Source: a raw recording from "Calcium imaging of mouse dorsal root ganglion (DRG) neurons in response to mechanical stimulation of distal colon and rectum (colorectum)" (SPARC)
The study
The authors record calcium signals in dorsal root ganglia (DRG, T12 to S1) still connected to the colorectum ex vivo, to characterise how colorectal afferents respond to mechanical and chemical stimuli and where their cell bodies lie.

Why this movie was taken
It is one of many recordings, collected ganglion by ganglion, and was not chosen for what it shows. It films the S1 DRG of a male mouse (25.8 weeks, zymosan group). VGLUT2 sensory neurons express GCaMP6f (brighter when calcium rises); widefield. The stimulus, read from the file name, is probably graded colorectal distension (15 to 60 mmHg steps); onset times are not recorded. Only a small share of a ganglion's neurons serve the colon. Top: fluorescence as deposited, reduced in size. Bottom: same field, aligned, showing each spot's rise over its baseline relative to its surroundings (black none, white 4%), lightly smoothed; it hides field-wide changes, and movement, focus shifts or debris can light it up. Rings or crescents during shifts are probably dust on the optics. 175 frames, 0 to 34.8 s; one frame in 12 kept, so brief events can be missed. Scale not recorded.

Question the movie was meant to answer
Do any neurons in this ganglion change their calcium signal during the recording, and if so, where and when?

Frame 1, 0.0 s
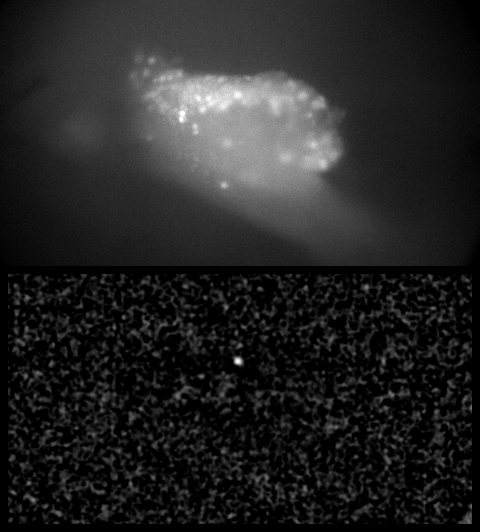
This S1 dorsal root ganglion houses the cell bodies of sensory neurons whose axons split, one branch running to the periphery, the other to the spinal cord. Somata crowd along one margin and around one end, while the paler middle and the tapering extension beyond it are probably axon bundles, with a nerve or root leaving the ganglion. In mouse, sacral ganglia supply the colorectum through the pelvic nerve, alongside many neurons serving skin, muscle and other pelvic organs; in a similar preparation only about 8% of the colorectal afferents recorded lay in S1, most of the rest in L6 (PMC6513768). Stretching the gut wall opens mechanosensitive channels in afferent endings; spikes travel to the ganglion and invade the soma, where voltage-gated channels admit calcium and GCaMP6f brightens. Graded distension would thus pick out the few colonic neurons, perhaps at different pressure thresholds.

Most neurons show no departure from their own baseline: their steady glow mixes GCaMP6f expression with resting calcium, and the relative-change map shows only noise over them. One neuron in the middle of the crowded margin is the exception, a compact, soma-sized rise. It may have been firing before or as filming began, spontaneously or because a stimulus was already on, or its resting calcium may simply be high now and drifting slowly; a single frame cannot separate these, or fully exclude a local artefact. Its decay or recurrence will be informative.

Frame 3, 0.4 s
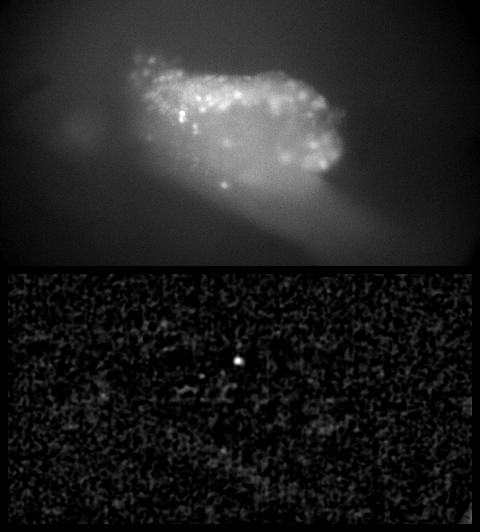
The same neuron in the middle of the crowded margin is still holding its calcium above baseline 0.4 s on, while its neighbours stay quiet. The rise sits on a distinct bright soma and lasts through the interval without spreading, which makes random noise unlikely and strengthens the reading of a single active cell. In other preparations, GCaMP6f takes a few hundred milliseconds or more to dim after brief firing, and sensory somata can clear calcium over seconds. The signal could therefore reflect continuing spikes, slow removal of calcium that entered before filming, or a slow drift of resting calcium. The map is near its 4% ceiling here, so a small rise or fall could be hidden.

No second neuron has clearly joined in. The ganglion lies still in this interval, so the faint arcs over the pale middle are not fresh movement; they are probably dust on the optics seen against tissue that rests off its average position. Activity confined to one cell fits a sparse afferent response, but equally spontaneous firing, and nothing yet ties it to the colon.

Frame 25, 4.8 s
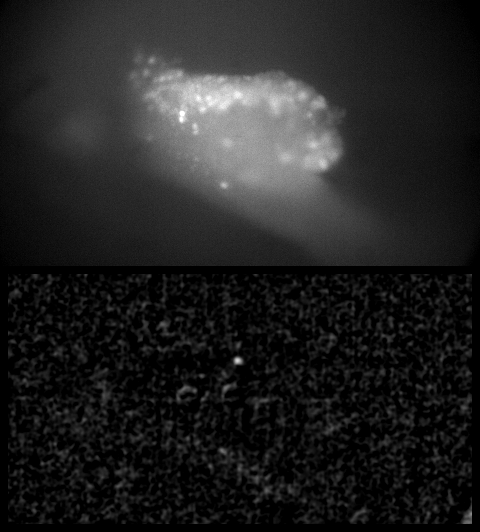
The active neuron in the middle of the crowded margin is slowly losing calcium. Its rise persists through every sampled moment but is smaller and dimmer by 4.8 s: relative to the tissue around it, its fluorescence has fallen by about 1%, with no clear second peak. Because the map was near its ceiling earlier, the decline began before it became visible there.

In other preparations, GCaMP6f dims within a second or so after a few spikes, so so slow a fall suggests more than one brief burst just before filming. The cell may be firing at a declining rate, its pumps and mitochondria may be clearing a large load, or its resting calcium may be drifting down. The ganglion lies motionless throughout, so nothing mechanical marks a stimulus that the cell could be adapting to. Bleaching or a slight focus drift could add to the fall, although its neighbours show no matching change.

No other neuron has convincingly joined in. The curved outlines over the pale middle keep their place and shape, as dust on the optics would.

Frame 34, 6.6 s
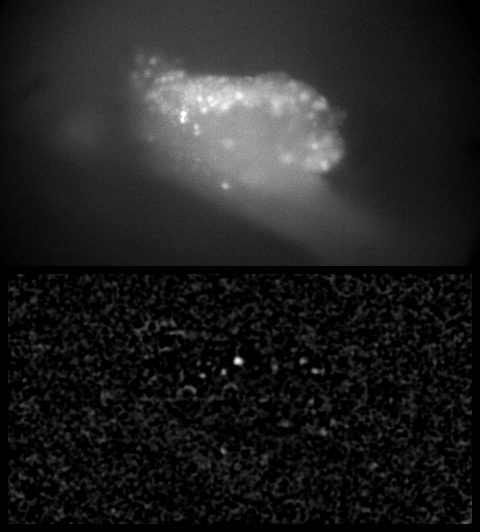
The ganglion is suddenly tugged, probably because the distending colon pulls on its nerve. After six motionless seconds it jerks at 6.2 s and by 6.6 s sits about a sixth of a soma's width from where it lay. When the same ganglion is filmed during mucosal shear it makes no comparable shift, and a published version of this preparation begins distension with pressure steps of 5 s (PMC6513768). The link to pressure remains an inference, since no pressure trace is shown.

Between 6.0 and 6.4 s several somata along the margin and around the rounded end show small rises together, already weakening slightly at 6.6 s. They coincide with the jerk, so displacement and refocusing probably raise contrast over many cells at once; weak recruitment of several afferents remains possible, and would be supported by a rise that grows in one soma alone.

The neuron in the middle of the crowded margin still holds calcium above its baseline, and its fall pauses: it is slightly brighter at 6.6 s than at 4.8 s. Its neighbours gain a similar half per cent or more at that moment, so this cannot be taken as renewed firing.

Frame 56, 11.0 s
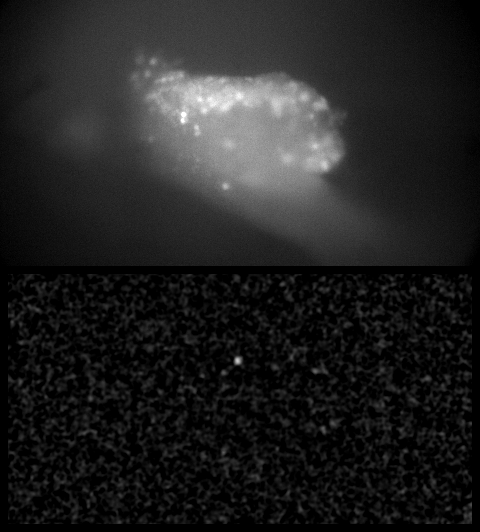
The neuron in the middle of the crowded margin is still the only cell with a convincing calcium signal, and it keeps losing it at its earlier pace, about 0.3% per second relative to the tissue around it. The ganglion meanwhile stays displaced by about a fifth of a soma's width throughout, as if the pull that began at 6.2 s were held. If that pull is colonic distension, this neuron neither speeds up, slows nor reverses its calcium loss while the gut is stretched, which argues against it being driven by that step. A fall lasting more than ten seconds far outlasts the decay of GCaMP6f itself after brief firing in other preparations; dwindling spikes, slow clearance or a drift of resting calcium remain possible.

The small rises in other somata along the margin and rounded end weaken over the first second after the jerk, then hold a low, fluctuating level until about 11.0 s, largely in step. Neurons with different endings and thresholds would rarely share such a course, whereas a held displacement would produce it. No recruitment of further afferents is evident.

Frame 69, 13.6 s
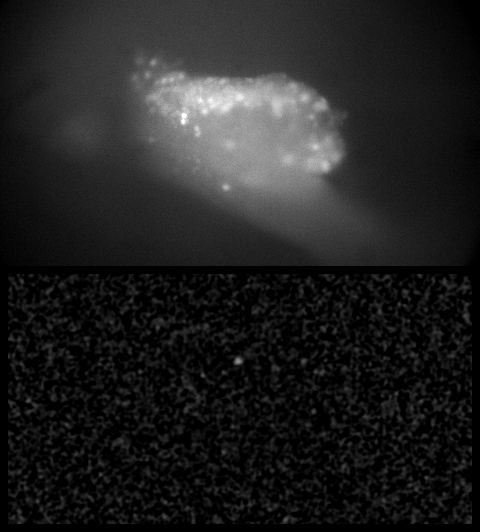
The ganglion is released and then pulled again, which probably marks the end of one distension step and the start of the next. It drifts back toward its starting place from 11.2 s, about 5 s after the first jerk, and between 12.6 and 13.2 s it jumps away once more, a little further than before. This timing matches the 5 s pressure steps used in a published version of the preparation (PMC6513768), although no pressure trace is shown.

The neuron in the middle of the crowded margin responds to neither event. Its rise stays compact and is clearly dimmer at 13.6 s than at 11.0 s, falling steadily with no second peak. A distension-driven afferent should gain calcium at the new step, so slow clearance or a drift of resting calcium explains this cell better than adaptation to the stretch.

A few somata toward the rounded end brighten weakly together at 12.8 to 13.2 s, in step with the jump, and are almost back to background at 13.6 s. From 11.4 to 12.4 s, during the return, a faint band follows the edge of the ganglion and its tapering extension. Both follow movement; no further afferent is convincingly recruited.

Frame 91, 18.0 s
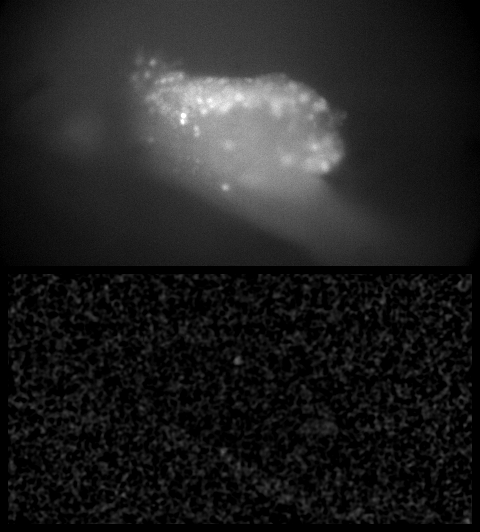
The neuron in the middle of the crowded margin keeps losing calcium while the ganglion is held displaced. Its rise is present at every sampled moment, with only small flickers, but by 18.0 s it stands only modestly above the noise. The decline runs at the same steady pace as before, about 0.3% per second, with no second peak and no sign of levelling off. The ganglion stays pulled about a third of a soma's width from its starting place until 17.6 s, so a second distension step was probably on for most of this interval, and this cell shows no visible response to it.

Its neighbours stay quiet through the held pull. At 17.8 to 18.0 s, as the ganglion starts to slide back, a faint, diffuse patch several somata wide appears over the rounded end, with weak traces at an isolated bright spot and along the ganglion's lower edge. Such a spread, arriving with the release, is probably movement. A genuine response in the cluster at the rounded end would have to persist and resolve into individual somata.

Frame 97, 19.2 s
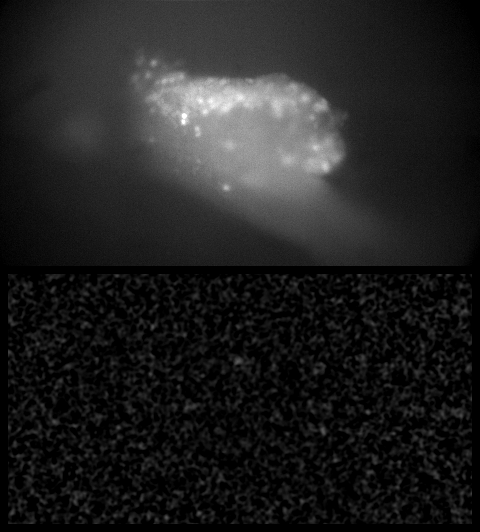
The ganglion slides back toward its starting place until about 19.0 s and then jumps away again at 19.2 s, probably the gap between two distension steps and the start of a third. The neuron in the middle of the crowded margin keeps losing calcium through both. Its rise is barely distinguishable from noise by 18.4 to 18.8 s and a faint trace remains at 19.2 s. That does not mean it has nearly reached rest: its fluorescence is still falling as fast as before, so it is only passing the level that the map uses as its baseline. A cell whose pumps were catching up with an old load would be expected to slow down; this nearly straight decline fits a gradual drift of resting calcium at least as well.

The diffuse patch at the rounded end does not pass the test set at 18.0 s: instead of resolving into individual somata, it narrows to a thin streak and is nearly gone by 19.2 s. A faint band along the ganglion's lower edge fades over the same second. Both accompany the slide, which favours tissue movement over firing in that cluster. No further afferent is convincingly recruited.

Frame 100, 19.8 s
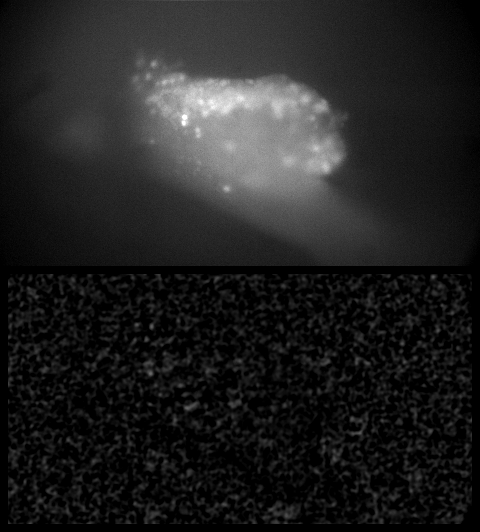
The ganglion settles into its largest displacement so far, about two fifths of a soma's width, as a third pull takes hold between 19.2 and 19.6 s. If this is a stronger distension step, no neuron answers it with a soma-sized calcium rise. The neuron in the middle of the crowded margin has sunk close to the map's baseline and is hard to tell from noise, but its fluorescence is still falling at the earlier rate. It has therefore not been shown to reach rest; it has only dropped to the level against which its change is measured.

No other neuron takes over. From 19.4 s, faint arcs and short streaks appear together over the pale middle and beside the rounded end, followed by weak flecks over the small group of cells at the opposite end. They arrive with the jump, and the arcs are too thin and curved to be filled somata. Movement, or dust on the optics shifting relative to the aligned tissue, explains them better than afferent firing.

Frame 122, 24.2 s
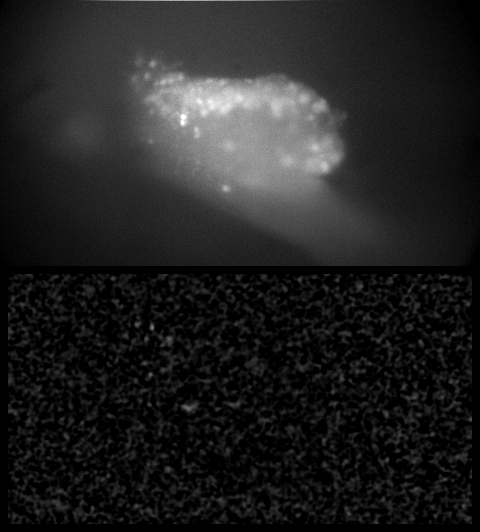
The ganglion is held in its third displaced position until 24.2 s, and the sampled neurons show no new convincing calcium response to whatever is pulling it. If, as the timing suggests, this is a 5 s distension step, then the neuron in the middle of the crowded margin is not excited by it: its fluorescence keeps falling, by roughly another 1% relative to its surroundings, and has now dropped through the map's baseline, so that a small area without background flicker begins to mark it near 24 s. Its loss of calcium signal is thus continuing, not finished.

The small group of cells at the end opposite the rounded one keeps its weak flecks, clearest around 22.8 to 23.4 s and still faintly present at 24.2 s. Several cells share them at similar strength, the flecks are smaller than a filled soma, and they appeared with the displacement and last as long as it does, so imperfect alignment or focus is likelier than firing; weak activity there is not excluded. A short streak over the pale middle also persists, without taking the shape of a soma.

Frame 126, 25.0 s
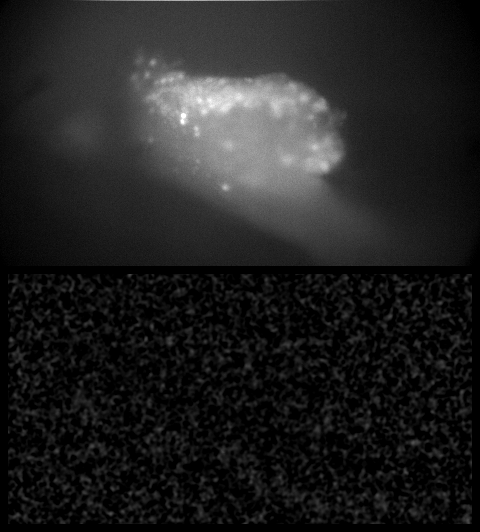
The ganglion is released again and its cells look quiet: from 24.2 s it slides back toward its starting place, and no sampled neuron shows a soma-sized calcium rise by 25.0 s. The neuron in the middle of the crowded margin lies below the map's baseline, its slow fall uninterrupted by the end of the pull, so neither the onset nor the removal of stretch visibly changes its calcium. No other afferent has taken over.

The weak flecks over the small group of cells at the end opposite the rounded one fade together between 24.4 and 25.0 s, and the short streak over the pale middle is lost by about 24.6 s. Their joint loss in less than a second, as position and probably focus change, strengthens the movement explanation over weak firing in that group. Calcium clearing from several active cells could also dim them, but would not be expected to remove the non-somatic streak at nearly the same time.

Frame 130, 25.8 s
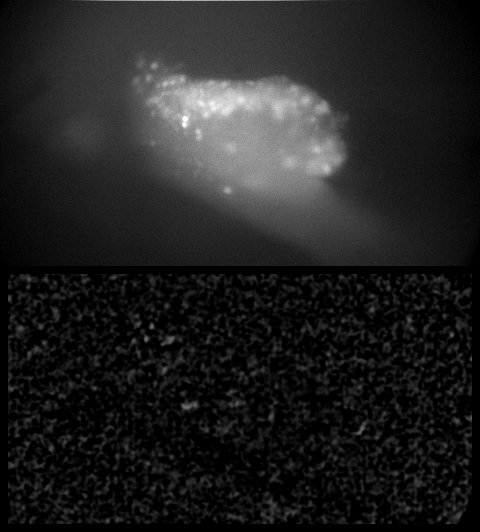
The ganglion is jerked away once more, and no neuron produces a convincing calcium rise with it. After sliding back until about 25.4 s, it jumps at 25.6 to 25.8 s to more than half a soma's width from its starting place, the furthest so far and about 6 s after the previous jump, probably the onset of a fourth and stronger distension step. The neuron in the middle of the crowded margin stays below the map's baseline and does not turn upward.

The sampled somata are quiet through 25.4 s. At 25.8 s, weak flecks are back over the small group of cells opposite the rounded end and the adjoining margin, together with the short streak over the pale middle and a thin one near the rounded end. Flecks and streak had vanished together around 24.6 to 25.0 s, so their joint return with the jump further favours movement and focus change over firing. Weak firing in the small group would need to persist as filled somata once the tissue settles.

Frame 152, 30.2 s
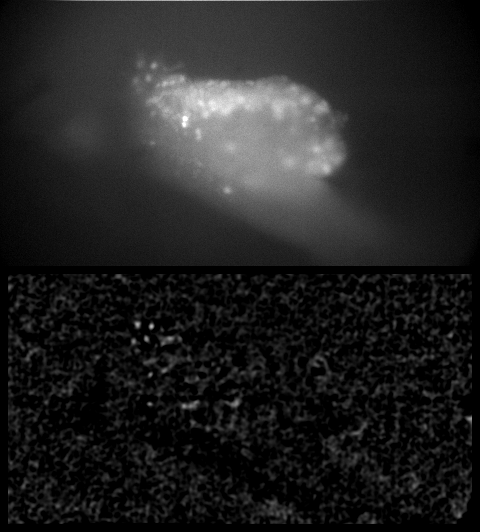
Several cells in the small group opposite the rounded end show a faint, shared rise that strengthens between 25.8 and 26.6 s and then persists to 30.2 s, but this is probably not afferent firing. The ganglion is held more than half a soma's width from its starting place for exactly this time, probably by the fourth distension step, and thin arcs over the pale middle, an incomplete ring and a streak near the rounded end strengthen and persist with the flecks. In three of the four clearest cells the centre also gains more than twice as much as the whole soma, which sharper focus would produce; extra calcium should brighten a soma more evenly. An afferent response to high pressure could follow the same schedule, so weak, sustained firing in the small group is not fully excluded.

The neuron in the middle of the crowded margin continues its slow fall, losing roughly another 1% of its fluorescence relative to its surroundings during the held pull. The strongest stretch of the sequence therefore does not re-excite it.

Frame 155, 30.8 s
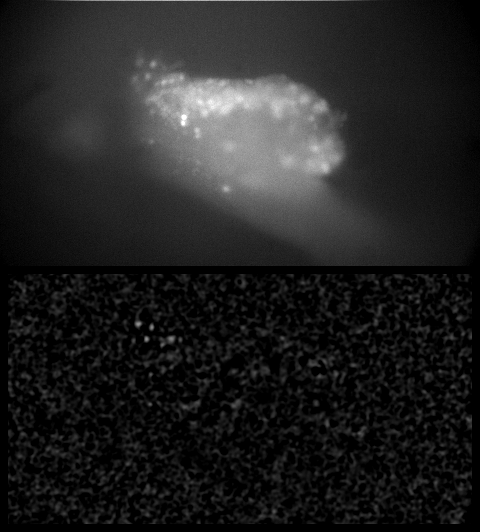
Neurons of the small group opposite the rounded end keep their faint shared rise to 30.8 s, slightly weaker, as the pull on the ganglion is let go. From 30.4 s the ganglion slides back, about 5 s after its largest jump, and the arcs over the pale middle and the streak near the rounded end fade with it until little remains. Those arcs therefore follow tissue position, as dust or misalignment would.

The flecks outlast the arcs, which would fit calcium clearing more slowly than tissue moves. But the ganglion has returned only about a quarter of the way by 30.8 s, and these cells are small, sharp spots at its edge, where a lingering focus change could lift them all together. Their common timing favours that over independent afferent firing. A rise in one cell out of step with its neighbours would be better evidence.

The neuron in the middle of the crowded margin remains below the map's baseline, with no sign of renewed drive.

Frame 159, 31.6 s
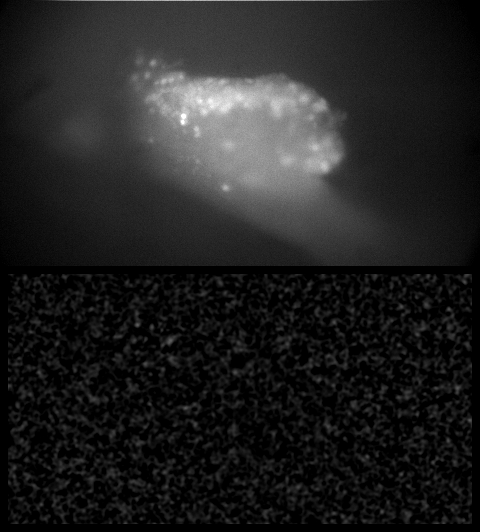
The small group of neurons opposite the rounded end loses its faint shared rise, leaving no convincing calcium signal in the ganglion by 31.6 s. The flecks over several neighbouring cells weaken together and only traces remain at 31.4 to 31.6 s, as the ganglion keeps relaxing toward its starting place, now about halfway back. No cell falls out of step with the others, so the evidence I asked for at 30.8 s does not appear. The loss matches a displacement or focus change that wears off gradually, and weakens the case for calcium entry there.

GCaMP6f could dim this quickly after firing stops, as it does in other preparations, so speed alone does not exclude activity. However, several afferents would have had to stop and clear calcium almost simultaneously, at the pace at which the tissue moves. The neuron in the middle of the crowded margin now shows plainly as a soma-sized area without even background flicker: its signal lies well below the map's baseline, and its slow fall goes on.

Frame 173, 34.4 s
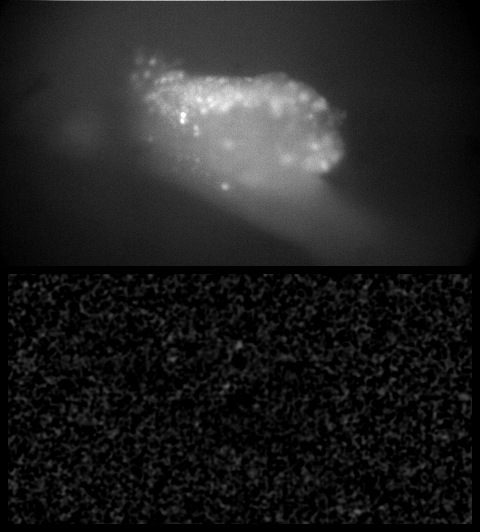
The ganglion stays quiet from 31.6 to 34.4 s as it drifts back toward its starting place, and no neuron produces a filled, soma-sized calcium rise. In the middle of the crowded margin, the early active neuron is marked by a compact area without even background flicker: its signal lies about 4% below its average for the recording and is still falling slightly.

The map's baseline includes the seconds when this cell was brighter, so a cell that has kept dimming must end below it. This is a continuation of the same slow fall, not a new inhibition. Its neighbours have lost far less, about 2% of their fluorescence in most cells against about 9% here, so shared bleaching explains little of it, and the soma dims nearly evenly from centre to rim, as falling calcium would do and defocus would not.

The faint fleck beside it, at the ganglion's edge from about 33.0 s, could be a side effect of comparing tissue with this dimmed neighbour, or slight movement. It is too small and weak to count as a newly recruited afferent. The small group opposite the rounded end shows no lasting return of its shared rise.

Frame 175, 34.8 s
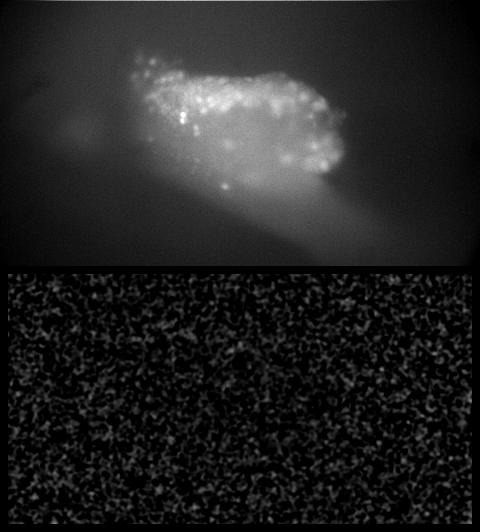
The ganglion ends the recording quiet, with no neuron showing a new soma-sized calcium rise between 34.4 and 34.8 s. At 34.6 s the early active neuron in the middle of the crowded margin still lies below the map's baseline, with the faint fleck beside it. Both are harder to make out at 34.8 s, but the flicker grows over the whole field at that moment, including outside the tissue, so this is noise rather than renewed calcium entry.

Over the sampled 34.8 s, only this one neuron changes its calcium signal convincingly. It is brightest in the first seconds and falls almost in a straight line, by about 8% relative to its surroundings, crossing the map's baseline at 19 to 24 s without levelling off. Four pulls on the ganglion, beginning near 6, 13, 19 and 26 s, each lasting about 5 s and each larger than the last, look like the four pressure steps, and none of them raises or bends this decline. A distension-driven response is therefore unlikely; a slow fall in resting calcium, or clearance of a load acquired before filming, fits better. The shared flickers elsewhere followed the pulls. Weak or brief responses could have been missed.

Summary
This S1 ganglion holds the somata of sensory neurons whose peripheral endings include, for a small share of cells, the colorectum. Spikes from the periphery can invade the soma and open calcium channels, and GCaMP6f then brightens. Over the 34.8 s, one neuron in the middle of the crowded margin stood out. Its signal was highest in the first seconds and fell almost in a straight line, about 0.3% per second and about 8% in all relative to its surroundings, still falling near the end. It was lost in the map's noise by about 20 to 24 s and lay below the map's baseline afterwards, because that baseline is close to its mid-recording level; it was not seen to reach rest.

The ganglion was pulled aside four times, at about 6 to 11, 13 to 18, 19 to 24 and 26 to 30 s, by 0.2, 0.3, 0.4 and 0.55 of a soma's width, with partial returns between. These pulls probably report four rising distension steps. Shared flickers in other somata, and in the small group opposite the rounded end, followed the pulls, so they were probably not firing. No neuron was convincingly recruited by any step.

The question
Answered for one cell. The neuron in the middle of the crowded margin changes its signal throughout, falling from the first second to near the end, with no step or bend at any pull. The unprocessed fluorescence agrees: it loses about 9%, against about 2% in a typical neighbour, and dims evenly across the soma, so bleaching and focus explain little. In a recording of the same layer during mucosal shear the same soma again falls smoothly, by about 5%, in nearly still tissue, and in a distension recording of another layer it slowly rises. Its slow change is therefore probably independent of the stimulus.

No other neuron gives a clear response. The small group is brightest at about 30 s, but follows the displacement. A rise of about 3% lasting a second in a single soma should have been detectable; single-spike signals could be missed, as one frame in 12 was kept.

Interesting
1. Tissue movement as a stimulus clock. Four pulls of about 5 s, each larger than the last, match the 15, 30, 45 and 60 mmHg steps of 5 s used in a published version of this preparation (PMC6513768). Recordings of this ganglion during shear lack them, and distension recordings from this and another mouse show pulls at similar times. I am fairly sure of the match, though pressure itself is not shown. Synchronised pressure logs would test it.

2. A slow calcium change that ignores the stimulus. A straight fall over 35 s is neither GCaMP6f decay nor a stepwise afferent response. It could be drifting resting calcium, dwindling spontaneous spikes or slow pumps and mitochondrial release. Recording spikes from the axon during long unstimulated imaging, then blocking them with tetrodotoxin or lidocaine, would separate these.

3. Shared rise in neighbouring cells. Most of these cells brighten more at their centres than overall, which points to focus. Still, in a shear recording of another layer the same group brightens in a square step with little sideways movement, so movement in depth needs excluding. Satellite glia couple more strongly through gap junctions after colonic inflammation (PMC4602093), so spread between neighbours is possible but of low confidence; a calcium-insensitive reference dye and gap-junction blockers would help.

